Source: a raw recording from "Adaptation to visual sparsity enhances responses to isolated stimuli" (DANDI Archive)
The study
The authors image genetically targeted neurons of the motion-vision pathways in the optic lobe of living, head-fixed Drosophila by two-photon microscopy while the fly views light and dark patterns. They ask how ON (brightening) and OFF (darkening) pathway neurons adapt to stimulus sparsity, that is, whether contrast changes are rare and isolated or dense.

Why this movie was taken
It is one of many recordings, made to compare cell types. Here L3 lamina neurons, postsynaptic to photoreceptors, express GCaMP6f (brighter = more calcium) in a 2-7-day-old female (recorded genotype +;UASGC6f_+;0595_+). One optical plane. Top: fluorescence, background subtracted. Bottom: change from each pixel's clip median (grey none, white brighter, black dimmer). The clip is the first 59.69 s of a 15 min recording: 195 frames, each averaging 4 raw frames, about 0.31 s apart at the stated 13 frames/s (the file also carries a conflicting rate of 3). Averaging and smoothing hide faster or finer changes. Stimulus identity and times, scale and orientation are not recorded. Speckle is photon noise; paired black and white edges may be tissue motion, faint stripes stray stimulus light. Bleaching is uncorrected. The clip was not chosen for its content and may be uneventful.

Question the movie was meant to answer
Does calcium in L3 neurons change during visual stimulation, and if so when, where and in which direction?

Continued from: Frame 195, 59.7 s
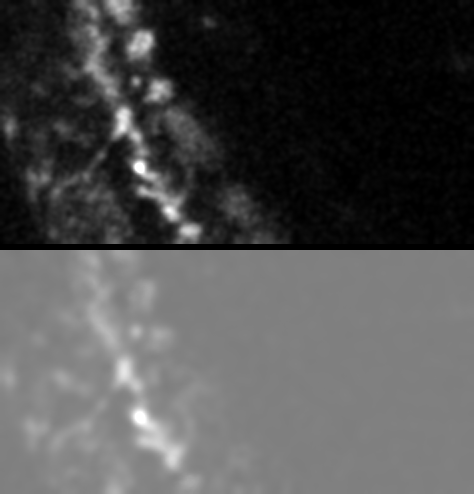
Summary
L3 neurons carry luminance from photoreceptors to the medulla. In other work, light releases histamine, which hyperpolarizes L3; darkening lets it depolarize, admit calcium and release transmitter, described as acetylcholine at its OFF-pathway targets [PMC11450186]. The beaded row is probably L3 terminals in neighbouring columns.

Calcium in this row stayed high, waning, until about 4 s, then ran through six cycles of roughly 2 s. It was high again from 17.5 to 21.2 s and reached median by 22.2 s. Lows followed, broken by four brief waves: upper to lower terminals near 27 s, lower to upper near 40 s, lower to upper at 46.2–47.1 s and upper to lower at 56.6–57.5 s. The first two crossed the row in about 0.3 s, the others in about 0.7–0.8 s. Nearly the whole row was high from 58.2 s.

Alternating dark and light screens, then passing dark objects on a lit background, would probably explain this sequence. Refocusing altered its apparent size, mainly early on.

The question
The movie answers this largely, by indirect evidence. Calcium in the row clearly changes in both directions, and until about 22 s and after 57.8 s these changes involve the whole row together. Photon grain in the empty field, which stray stimulus light would raise, changes with opposite sign: it increases before each fall and drops just before each rise. Two other L3 flies show highs and brief peaks at closely similar times, and L5 neurons of the ON pathway, in another fly, rise when the early L3 cycles fall. Calcium therefore probably rises in dark and falls in light. Steady short-cycle peaks argue against bleaching, and neither focus nor bleaching explains the ordered waves.

Without the stimulus record, the movie cannot identify the moving objects, separate L3 adaptation from small luminance changes, or confirm every labelled process as L3.

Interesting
1. Four calcium waves cross the row, two in each direction and at two speeds. This suggests retinotopic responses to moving dark objects rather than a fixed conduction path. I am confident of the order, moderately so of the cause. Aligning stimulus records, mapping each terminal's receptive field and reversing a moving bar would test it.

2. Both long highs, before 4 s and from 17.5 to 21.2 s, wane slowly while the stray light stays low, then end abruptly when it rises. L3 may combine sustained and adapting components, but refocusing or bleaching could contribute. My confidence is moderate. Dark steps of several durations, with voltage imaging and a calcium-insensitive reference fluorophore, would separate these.

3. The patch beside the lower row switches off before the row in every early cycle, and peaks with or before the adjacent terminals in all four waves. It probably contains separate neurites with faster, more transient responses. Confidence in the timing is fairly high; in the identity, low. Faster volumetric imaging, receptive-field mapping and sparse single-cell labelling would test this, and show whether the thin process belongs to L3.

